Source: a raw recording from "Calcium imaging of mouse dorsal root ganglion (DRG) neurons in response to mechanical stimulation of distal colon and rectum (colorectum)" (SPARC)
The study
The authors remove mouse colorectum with its spinal nerves and dorsal root ganglia (T12 to S1) still attached, keep them in warm Krebs solution, stimulate the colorectum mechanically and chemically, and image the ganglia to find which neurons respond and where they lie.

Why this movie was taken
It is one of many recordings, made to survey ganglia under each stimulus; it was not chosen for what it shows. It films the L1 ganglion of a male mouse, 13.5 weeks, saline group. VGLUT2 sensory neurons express GCaMP6f (brighter when calcium rises). The stimulus, read from the file name, is probably graded colorectal distension (15 to 60 mmHg); onset times are not recorded. Only a small share of a ganglion's neurons serve the colon. Widefield; top: fluorescence as deposited, reduced in size. Bottom: same field, aligned, each spot's rise over baseline relative to its surroundings (black none, white 4%), lightly smoothed in space and time. It hides field-wide changes; focus shifts, movement or debris can light it up, and rings or crescents are probably dust. 180 frames, 0 to 29.8 s, one kept in 10, so brief events can be missed. Scale not recorded; the record's pixel size and frame rate do not fit this file.

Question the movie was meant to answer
Do any neurons in this ganglion change their calcium signal during the recording, and if so, where and when?

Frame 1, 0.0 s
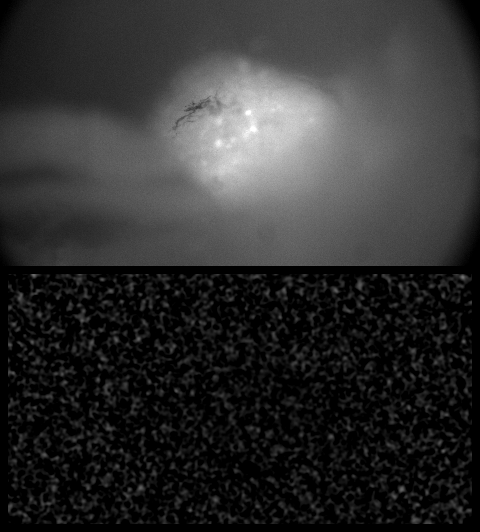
The L1 dorsal root ganglion sits at rest here, a swelling packed with sensory cell bodies that glows above the dimmer tissue extending from it to one side, probably its root or spinal nerve. Each neuron is pseudounipolar: one axon branch runs to the periphery and the other to the spinal cord. In mice, colorectal afferents reach ganglia at this level mainly through the lumbar splanchnic nerves. Distension stretches their endings in the gut wall, mechanically gated channels depolarise them, and spikes travel to the ganglion. Where spikes invade the soma, voltage-gated calcium channels open and GCaMP6f brightens, so a somatic flash reports firing that began in the colon. Graded pressure, if that is the stimulus, would separate low- from high-threshold afferents, and only a few cells should answer.

A handful of compact somata near the middle of the ganglion already stand out, but steady brightness may mean high GCaMP6f expression, a superficial position or raised resting calcium rather than firing. The diffuse glow is probably out-of-focus neurons and axons beneath. The dark branching patch is probably pigment cells on the capsule, which would mask neurons below. The rise-over-baseline map shows only scattered noise, with no cell-sized focus over the ganglion, so no neuron is detectably responding yet.

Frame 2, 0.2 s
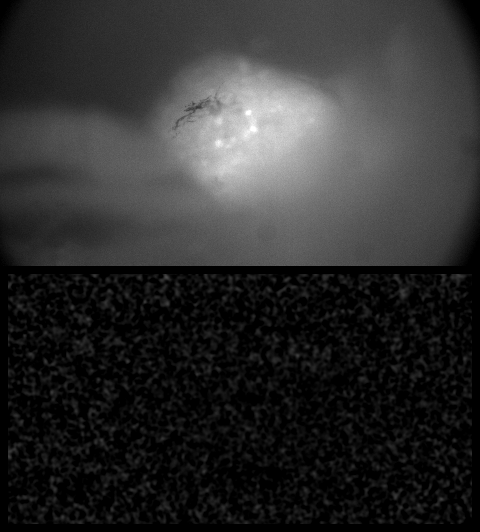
The ganglion's neurons stay quiet over this interval: the same few somata near its middle hold their brightness, and the rise-over-baseline map still shows only fine noise, fainter than before, with no soma-sized focus over the ganglion. A burst of spikes could have begun to show in this time, since in other neurons GCaMP6f typically brightens within tens to a couple of hundred milliseconds, though a single somatic spike might stay below the noise in widefield. The simplest reading is that no visible colonic afferent is firing enough to load its soma with calcium, either because distension has not started or because the pressure is still below threshold. The steadiness of the bright somata fits high GCaMP6f expression or a superficial position better than a calcium transient, but 0.2 s is too short to exclude sustained firing with a calcium plateau.

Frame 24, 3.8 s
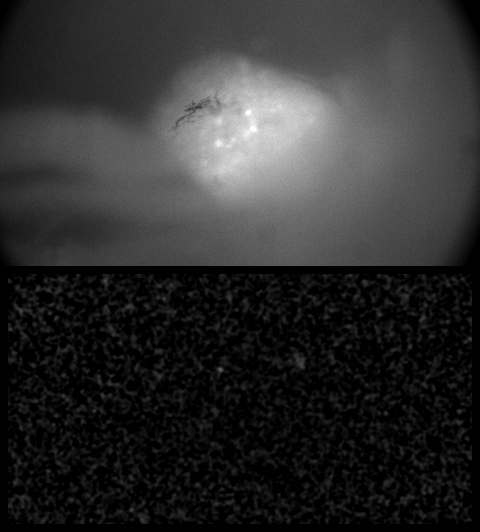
One neuron probably fires for several seconds and is still winding down. A compact focus beside the pigment patch, on the side facing the ganglion's centre, is barely above noise at 0.8 s, clear by 1.3 s and strongest around 2.0 to 2.7 s, when its fluorescence is about 4% above its surroundings; by 3.8 s it has lost more than half of that. In similar ganglia GCaMP6f resolves single spikes up to about 4 Hz [PMC6513768], so a slow rise and a decline lasting over a second suggest a spike train that thins out rather than one spike. The ganglion stays still throughout and the spot is round in the fluorescence itself, so tissue shift against the dark edge is an unlikely cause.

Farther from the pigment, a smaller focus with a diffuse neighbour appears at 2.7 to 3.2 s; by 3.8 s mainly the diffuse one remains, perhaps a deeper, defocused cell. Beside one of the bright somata a much weaker rise of about 1% shows around 1.7 to 2.5 s. The other brightest somata stay steady, consistent with high resting fluorescence. The staggered onsets could reflect different distension thresholds, but spontaneous firing is equally possible without a stimulus time.

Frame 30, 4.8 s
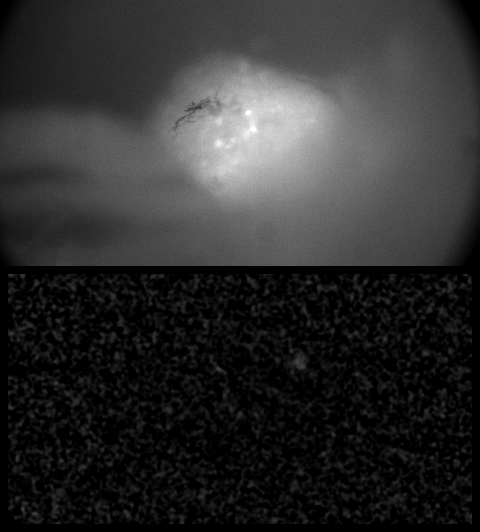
One neuron probably keeps firing: the diffuse focus away from the pigment, present since about 3 s, holds through the interval and is broader and slightly clearer by 4.8 s. Persistence well beyond a single-spike GCaMP6f decay would need repeated spikes that keep calcium entry ahead of pumping and buffering. Its spread fits a soma below the focal plane, though local tissue movement could also produce a slow, soft patch. A slowly adapting distension afferent could behave this way, but nothing here shows the pressure.

On the outer side of the pigment patch, a small round focus appears at 4.0 s, peaks at about 2% at 4.2 to 4.3 s and is lost by 4.7 s. This could be a brief burst in one neuron, since it begins before the ganglion makes a very small slip at about 4.3 s, but a drifting particle is possible.

The earlier focus on the pigment's inner edge keeps fading smoothly toward baseline, as calcium would once spiking thins out. The faint, thin streak left there by 4.8 s follows the small slip, so displacement of a pigmented process probably draws the streak but does not explain the earlier round flash. The brightest somata stay steady.

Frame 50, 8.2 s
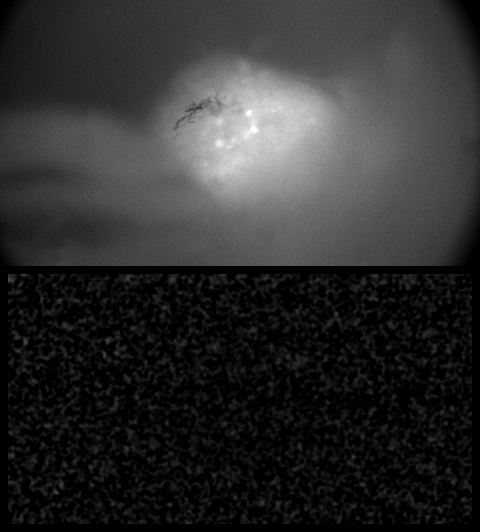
Two neighbouring neurons away from the pigment probably pass from activity back to rest. The compact focus on the central side of the diffuse one, the same spot that flashed near 3 s, rises again at about 5.5 s and once more, more weakly, at about 7.0 s before it is lost near 8 s, while the diffuse focus peaks around 5 s and fades after 6.3 s. Three rises of 1 to 2% at one site favour a repeatedly bursting soma over drifting debris, and side-by-side foci with different time courses suggest two cells rather than one. Once spiking stops, pumps and buffers lower somatic calcium and GCaMP6f dims.

A weak rise of about 1% beside one bright central soma shows from about 5.5 to 7.3 s and may be a brief spike train.

At about 6.1 s the whole ganglion jumps sideways by roughly a tenth of a cell and then holds the new position to the end of the interval. A held jump looks like a pull through the attached nerves, perhaps from a pressure step in the colon, but the cause is not shown. The two neighbours and the bright soma were already raised before it, so the jump started none of them, and no new cell visibly lights up as it occurs.

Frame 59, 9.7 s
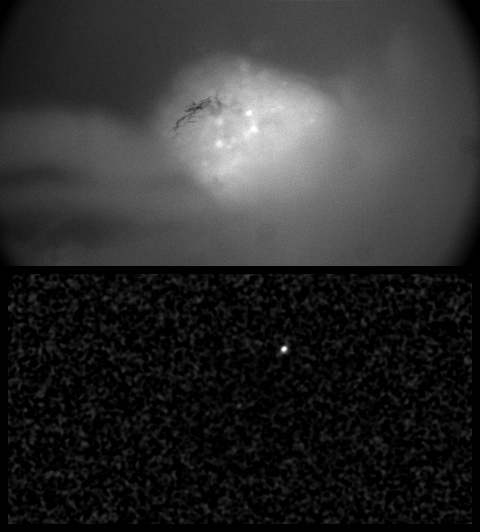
One neuron near the ganglion's margin, on the side away from the pigment, fires in the clearest response so far. Its focus is barely above noise at 8.7 s, distinct at 9.0 s and strong from 9.2 s to now, and the matching spot in the ganglion itself brightens by about 6% over its surroundings, beyond the map's 4% limit. This rise over several hundred milliseconds fits spikes invading the soma and opening calcium channels faster than pumps and buffers can clear the load. Its persistence favours a train over a single spike.

The ganglion holds still in its displaced position and the pigment edges do not light up, which argues against tissue shift; a particle settling there is less likely but possible. The site was at noise earlier and lies a few cell widths from the small focus seen at 3 to 7 s, so this is a separate cell. Its firing starts about 2.5 s after the ganglion's jump at 6.1 s; if that jump marks a pressure step, the onset of stretch did not trigger it directly, so slow recruitment, a contraction or spontaneous firing are the alternatives.

Just before, at 8.5 to 8.7 s, a faint compact flash appears at one site deeper inside the ganglion, beyond the bright somata, possibly a few spikes in another cell.

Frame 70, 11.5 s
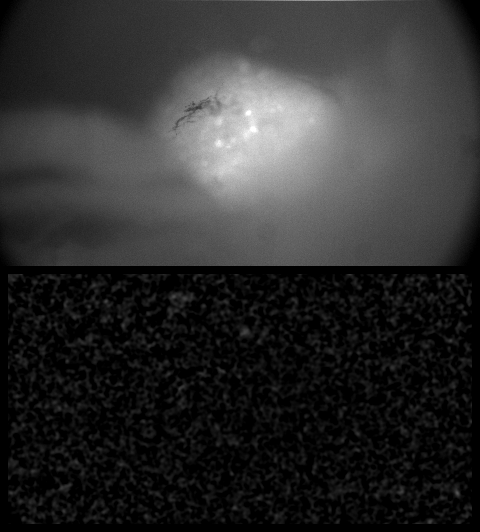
The marginal neuron fires a second burst, stops and clears its calcium. Its signal dips to about 2% by 10.2 s, jumps back above 5% at 10.3 s, then falls over about a second to near noise by 11.3 s. The sharp recovery suggests two bursts rather than one steady train, and the smooth fall suits pumps and buffers lowering calcium as spikes cease. The focus stays in place throughout, which favours a soma over a drifting particle.

At about 10.8 s the ganglion jumps back towards its earlier position, having been held displaced for some 4.7 s. Published recordings from this kind of preparation used distension steps of 5 s [PMC6513768], so the pull probably marks one pressure step and its release. The cell's calcium was already falling before the release, so the release need not have silenced it, although lower wall tension could have helped keep it quiet.

A weaker, diffuse rise forms at a bright round body on the ganglion's edge just as the tissue moves, clearest at 11.2 s, and a similar faint patch appears beyond the ganglion, where no neurons are expected. Displacement explains both better than a deeper neuron firing.

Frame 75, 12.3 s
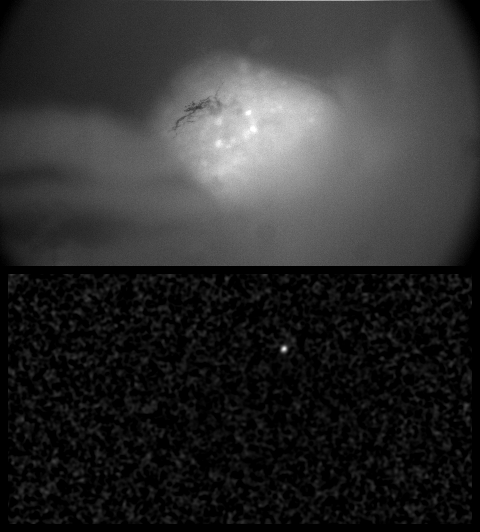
A neuron near the ganglion's margin, on the side away from the pigment, starts firing, and it is the same cell that fell silent around 11.3 s, since the focus returns to the same spot. Its site is at noise at 11.7 s, a faint point appears at 11.8 s, and it sharpens and brightens through 12.0 and 12.2 s to its strongest now. A climb over about half a second suggests repeated spikes, each adding calcium before pumps and buffers clear the last, rather than one spike followed by decay.

Firing again after roughly half a second of near-baseline calcium points to bursting, and argues against a particle that had merely settled and left. The restart comes while the ganglion rests in its returned position, with no new pull at 11.8 s. If such pulls mark pressure steps, the cell has begun again between steps, which favours intrinsic spontaneous firing or a colonic contraction over a renewed step of distension.

The diffuse rise at the ganglion's edge and the patch outside it both fade by 11.8 s. Their shared course strengthens the case for tissue shift over a deeper neuron. The bright central somata show no matching rise.

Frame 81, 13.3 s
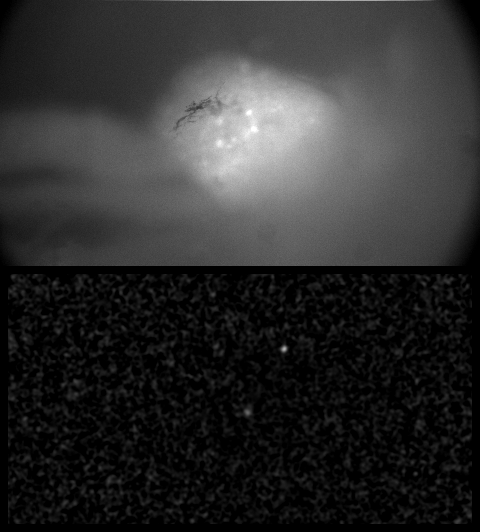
The marginal neuron keeps firing for most of another second and then eases off, while a second neuron deeper inside the ganglion probably starts. The marginal focus holds strong from 12.3 to 13.0 s, reaching about 6%, and has lost close to half of that by 13.3 s. A single spike's calcium would probably have been falling well before then, so spikes must have kept replacing what pumps and buffers removed; the decline suggests that discharge is slowing.

Between 12.3 and 12.7 s the ganglion jumps sideways again, much as it did at 6.1 s, and stays there. If this is the next pressure step, the marginal cell was already firing before it.

The new focus lies just beyond the bright central somata, on the side away from the pigment, at the site that flickered at 8.5 s. It emerges around 13.0 s and is clearer now, still much weaker than the marginal cell. A few spikes, or a defocused soma, would look like this. It begins after the jump has finished, and the brighter somata nearby do not light up, so movement is a weak explanation. Its start about half a second into the held shift would suit a stretch-evoked response, but a chance coincidence with spontaneous firing is just as possible from one event.

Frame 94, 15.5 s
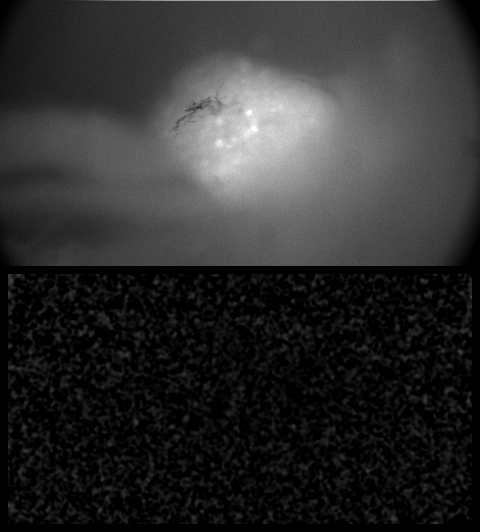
The marginal neuron fires one more burst and then falls silent, and the deeper neuron also stops. The marginal focus dims to about 2% by 13.7 s, rebounds to its strongest peak of about 7% at 14.0 to 14.3 s, is weak at 14.8 s and is lost in noise by about 15.5 s. The rebound means fresh spikes reloaded the soma before its calcium had cleared, so the easing at 13.3 s was a lull between bursts rather than the end of firing. The final decline suits pumps and buffers clearing calcium after spiking ends.

The deeper focus is clearest at 13.7 to 14.0 s, when its rise reaches about 2%, is weak by 14.3 s and is gone by 14.8 s. It climbs while the marginal cell is in its lull and fades while that cell is at its peak, so the two probably fire independently, and a shared focus shift is unlikely.

The ganglion stays displaced for the whole interval. If that displacement tracks colonic pressure, both cells fell silent while the stretch was still held. Rapid adaptation could do this, but repeated, irregularly spaced bursts, some begun before the pull, fit spontaneous discharge or colonic contractions better than encoding of a held pressure.

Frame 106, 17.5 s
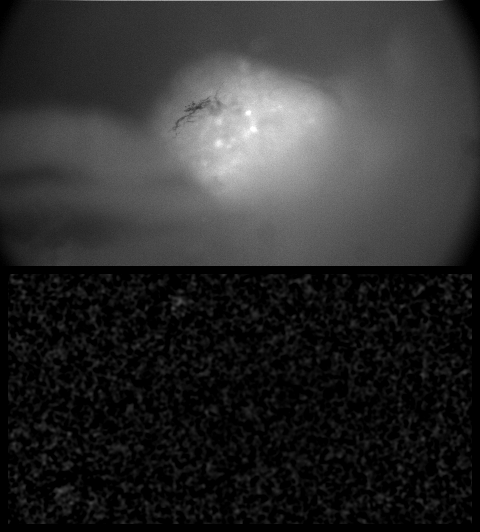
The ganglion's neurons stay quiet for these two seconds. The marginal cell and the deeper one both remain near noise, and no clear new soma-sized focus appears over the ganglion. For the marginal cell this pause is already several times the roughly half-second gap before its previous restart, so its run of bursts has probably ended, at least for now. Isolated single spikes could still hide below the noise.

At about 17.2 s the ganglion jumps back, ending a displacement held for some 4.7 s since 12.5 s. This second pull lasts as long as the first, which strengthens the idea that distension steps tug the ganglion through its nerves. The marginal cell had been silent for about 2 s by then, so a fall in wall tension at the release cannot be what stopped it; adaptation or the end of a spontaneous run remain.

Two faint, soft patches appear at 17.5 s, one just beyond the ganglion's edge on the pigment side and the other far off, over the dim tissue beside it. Sensory somata are not expected at either place, and the first patch lies where one appeared after the earlier release, so displaced tissue or material is likelier than firing.

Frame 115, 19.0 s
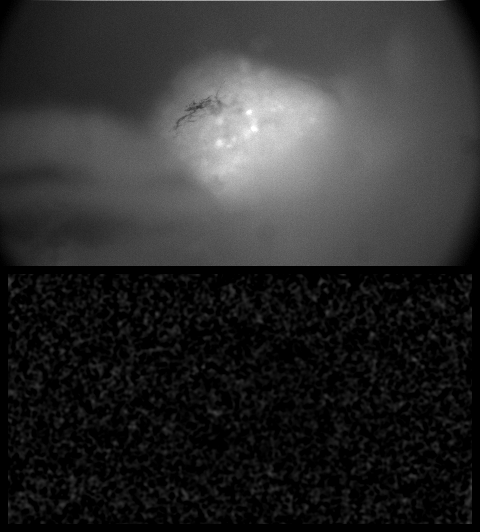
The ganglion's neurons stay almost quiet. The marginal cell remains at noise and has now gone about 3.5 s without a visible burst, against a gap of roughly half a second before its earlier restart. This strengthens the reading that its run of bursts has ended rather than paused, though it cannot separate adaptation from a long spontaneous interval.

The deeper neuron may fire a few more spikes. A very weak rise, under 1%, can be made out at its site from about 17.6 to 18.6 s and is gone by 19.0 s. Recurrence at the place that was active around 14 s favours the same soma, but the signal barely exceeds the noise, and the ganglion is still relaxing slowly after its release at 17.2 s, so displacement explains it about as well.

The two soft patches outside the ganglion have gone by 18.0 s, as transient effects of that release would. From about 18.8 s the ganglion begins to move again, now in a new direction.

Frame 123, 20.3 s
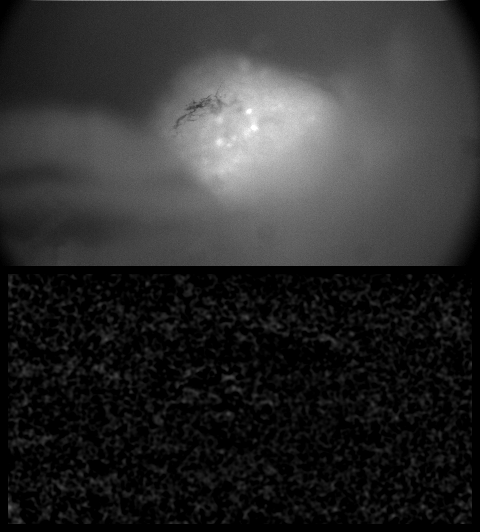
The ganglion makes its largest movement so far while its neurons stay quiet. Between about 18.8 and 19.1 s it jumps by roughly a third of a cell width, then holds and creeps slightly farther to 20.3 s. Faint, thin rises then appear along the pigment branches and short streaks form around the bright central somata and persist. A firing neuron should fill a compact soma, whereas these trace the borders of dark pigment and bright cells, as displacement would. The neighbouring root or nerve appears to move less, so the tissue itself is being pulled rather than the whole picture shifting. Following two smaller jumps at about 6.1 and 12.5 s, this looks like a stronger tug through the attached nerves, probably the next and higher distension step.

A weak spot beside one bright soma at about 19.0 to 19.6 s lies at a different place from the deeper cell and comes with the jump, so displacement is its simplest explanation.

The marginal and deeper neurons show no new focus, so the marginal cell has been visibly silent for nearly 5 s. If this is a stronger step, neither cell answers its onset, which counts against both as graded distension afferents. Movement without a flash from the marginal cell also supports calcium as the source of its earlier bursts.

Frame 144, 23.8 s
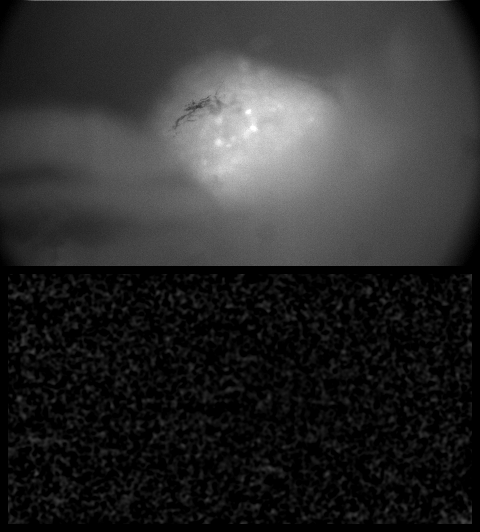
The ganglion's neurons stay quiet while the tissue is held displaced, and then it springs back. From 20.3 s the ganglion keeps its new position, creeping slightly farther, and at about 23.7 s it starts an abrupt return that is half complete by 23.8 s. The displacement has lasted about 4.8 s, like the two earlier ones, which fits a third tug from a distension step held for about 5 s. Thin streaks along the pigment branches and beside the bright somata persist to about 23.3 s, with a faint band along the border of the dim tissue that is probably root or nerve, clearest around 22.0 to 22.6 s, and all of this is lost in noise by 23.8 s. Borders of pigment, cells and nerve fit displacement, since calcium entry should fill individual somata.

The marginal cell shows no new focus, so it has been visibly silent for about 8 s, longer than its whole run of bursts from 8.7 to about 15 s. A stretch afferent would be expected to fire at least as strongly in the largest pull, if this pull reports the highest pressure. Its silence therefore favours spontaneous bursts, or inactivation after its earlier run, over graded coding of distension.

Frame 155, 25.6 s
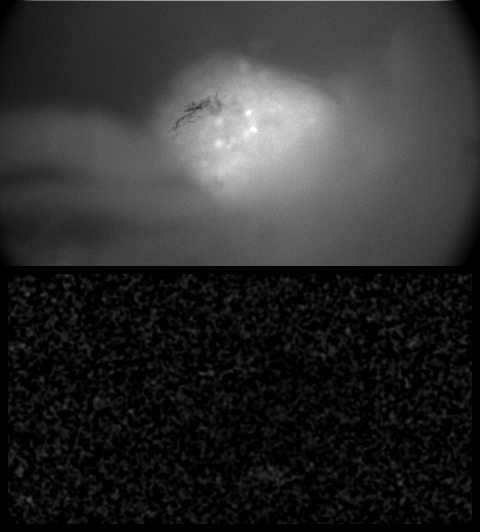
The ganglion finishes springing back by about 24.0 s and then relaxes slowly over the next second or two, as soft tissue does when a pull is released, while its neurons stay quiet. The marginal cell has now gone about 10 s without a visible burst. The rise-over-baseline map holds only fine noise over the ganglion, with nothing soma-sized at the marginal or deeper cell. The bright somata and the pigment move together in this slow relaxation, yet no clear streaks form along their borders, so this small displacement produces no false flashes.

A very faint, soft patch lies just beyond the ganglion's margin on the side away from the pigment, discernible at 24.5 to 24.6 s and again from 25.3 s to now. It is barely above noise, broader and more ragged than a soma, and sits over defocused tissue, so movement or drifting material is likelier than a neuron firing.

No cell answers the release. The lasting silence fits a spontaneous burster at rest, or an afferent no longer driven once the colon has emptied, and sparse single spikes could still be missed.

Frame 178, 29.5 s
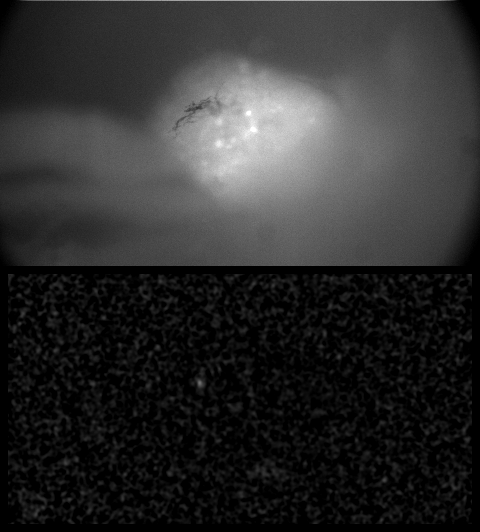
Two neurons beside the pigment probably fire in turn after several quiet seconds. At the outer tip of the pigment branches, a compact focus emerges around 26.0 s, is strongest near 26.7 s at about 3.5%, is almost lost at 27.6 s, returns at 28.0 to 28.1 s and is gone by 28.8 s. From about 27.8 s a second focus grows on the pigment's inner edge and persists to now. It lies several cell widths from the site active around 2 s, so it is a different cell. Recurrence at a fixed spot suits bursts that reload somatic calcium, and the different time courses argue against one shared focus shift.

Both sites adjoin dark branches, but the ganglion now drifts only very slowly and makes no jump, and the foci are compact in the fluorescence itself, so firing is the better explanation for both. The inner focus, slightly elongated with faint streaks beside it, is the less certain. Neither cell lit up during the three earlier held pulls. They begin about 2 s or more after the last release, so if the pulls mark distension, this firing is not driven directly by a step.

The marginal cell remains silent, about 14 s now. The soft patch beyond the margin lingers and still looks like movement or drifting material.

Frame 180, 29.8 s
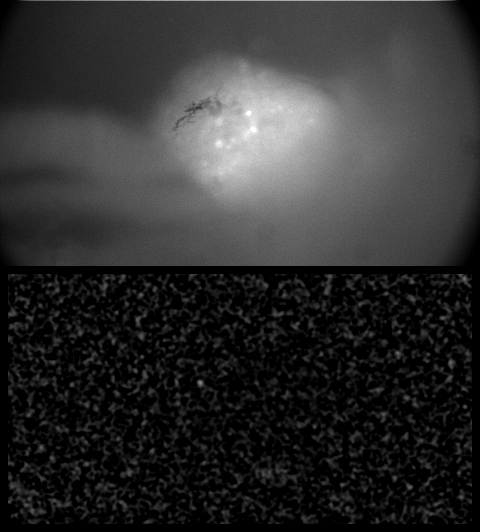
The neuron on the pigment's inner edge probably still holds raised calcium as the recording ends. Its focus persists from 29.5 to 29.8 s at about 2%, and the streaks beside it fade, leaving a smaller, rounder spot. That shape suits a soma better than a displaced pigment edge, and the ganglion is still, so firing is the better reading. It has climbed gradually for about two seconds since 27.8 s, so repeated spikes are likelier than one. The map's noise rises everywhere at 29.8 s, probably because smoothing has fewer frames to average at the end, so it does not indicate wider activity.

The marginal cell stays silent to the end. Its bursts between about 8.7 and 15 s remain the recording's firmest calcium response, with the deeper cell and those beside the pigment less certain. Few, unsynchronised cells would suit sparse colonic innervation, but none of them followed the ganglion's three held pulls, the best available clue to the distension steps. Spontaneous firing is therefore at least as likely as evoked firing.

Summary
The L1 ganglion holds the cell bodies of sensory neurons, a small share of which serve the colon. When spikes invade a soma, calcium enters through voltage-gated channels and GCaMP6f brightens; pumps and buffers then clear the load and it dims. Most of the ganglion showed no detectable change. From about 1 to 5 s a focus beside the pigment patch rose by about 4% and decayed, and from about 3 to 8 s two neighbouring foci rose by 1 to 2% and faded, one of them three times. The firmest response came from a cell near the margin away from the pigment: it brightened by 6 to 7% from 8.7 s, nearly cleared by 11.3 s, rose again from 11.8 s, peaked once more at 14.0 to 14.3 s and was lost by about 15.5 s. A second, deeper neuron flickered at 8.5 s and fired weakly from about 13.0 to 14.5 s. After a quiet spell, two foci beside the pigment brightened after 26 s, one lasting to the end. Meanwhile the ganglion was pulled sideways and held three times, at about 6.1 to 10.8, 12.5 to 17.2 and 18.9 to 23.7 s, the last pull being the largest.

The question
Mostly answered for whether, where and when. One neuron near the margin very probably changed its calcium between 8.7 and about 15 s, in several bursts; 9.2 to 9.7, 12.3 to 13.0 and 14.0 to 14.3 s show it best, in the fluorescence itself as well as the map. The focus beside the pigment at 1 to 5 s and the one after 26 s are probably neurons too, being compact and rising while the tissue was still. The deeper cell, the pair at 3 to 8 s and the last focus are weaker. Pressure was not recorded, but the three held pulls probably mark distension steps: each lasts about 4.7 s, close to the 5 s steps published for a similar preparation [PMC6513768]; another probable distension recording of this ganglion and a named distension recording of a T12 ganglion show similar series, and two shear recordings of this ganglion do not. Extrapolating their spacing, a first and lowest step may have run from the start to about 4.3 s. On that reading no cell followed the steps, so evoked firing from the colon is not demonstrated. Brief or field-wide changes could be missed.

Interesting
First, the marginal neuron did not behave like a graded distension afferent. It began about 2.5 s into one pull, restarted before the next, stopped while that one was still held, and stayed silent through the largest. Its site was also silent in a shear recording at what looks like the same focus and in another probable distension recording at a different focus. Spontaneous bursting or colonic contractions would explain this best. I am fairly sure of the timing against the pulls, less so that the pulls are pressure steps. Synchronised pressure and gut-motion recording, then cutting the nerve to the colon, would test both.

Second, the few brightest central somata barely changed, apart from doubtful rises of about 1% beside one of them near 2 and 6 s. They may express more GCaMP6f, lie superficially, or have high resting calcium, perhaps from stress or injury. The steadiness is fairly certain, its cause unknown. High-potassium or capsaicin challenge would test whether they still respond, and ratiometric or lifetime calcium imaging would measure their resting level.

Third, a dark branching patch, probably capsular melanocytes, sits beside several foci. It drew false streaks when the tissue jumped, most clearly at 19 to 23 s, but the compact foci beside it came between jumps. It could also hide neurons. Its identity is a guess. Albino littermates or melanocyte staining would test that, and a calcium-insensitive reference fluorophore would separate movement from calcium.

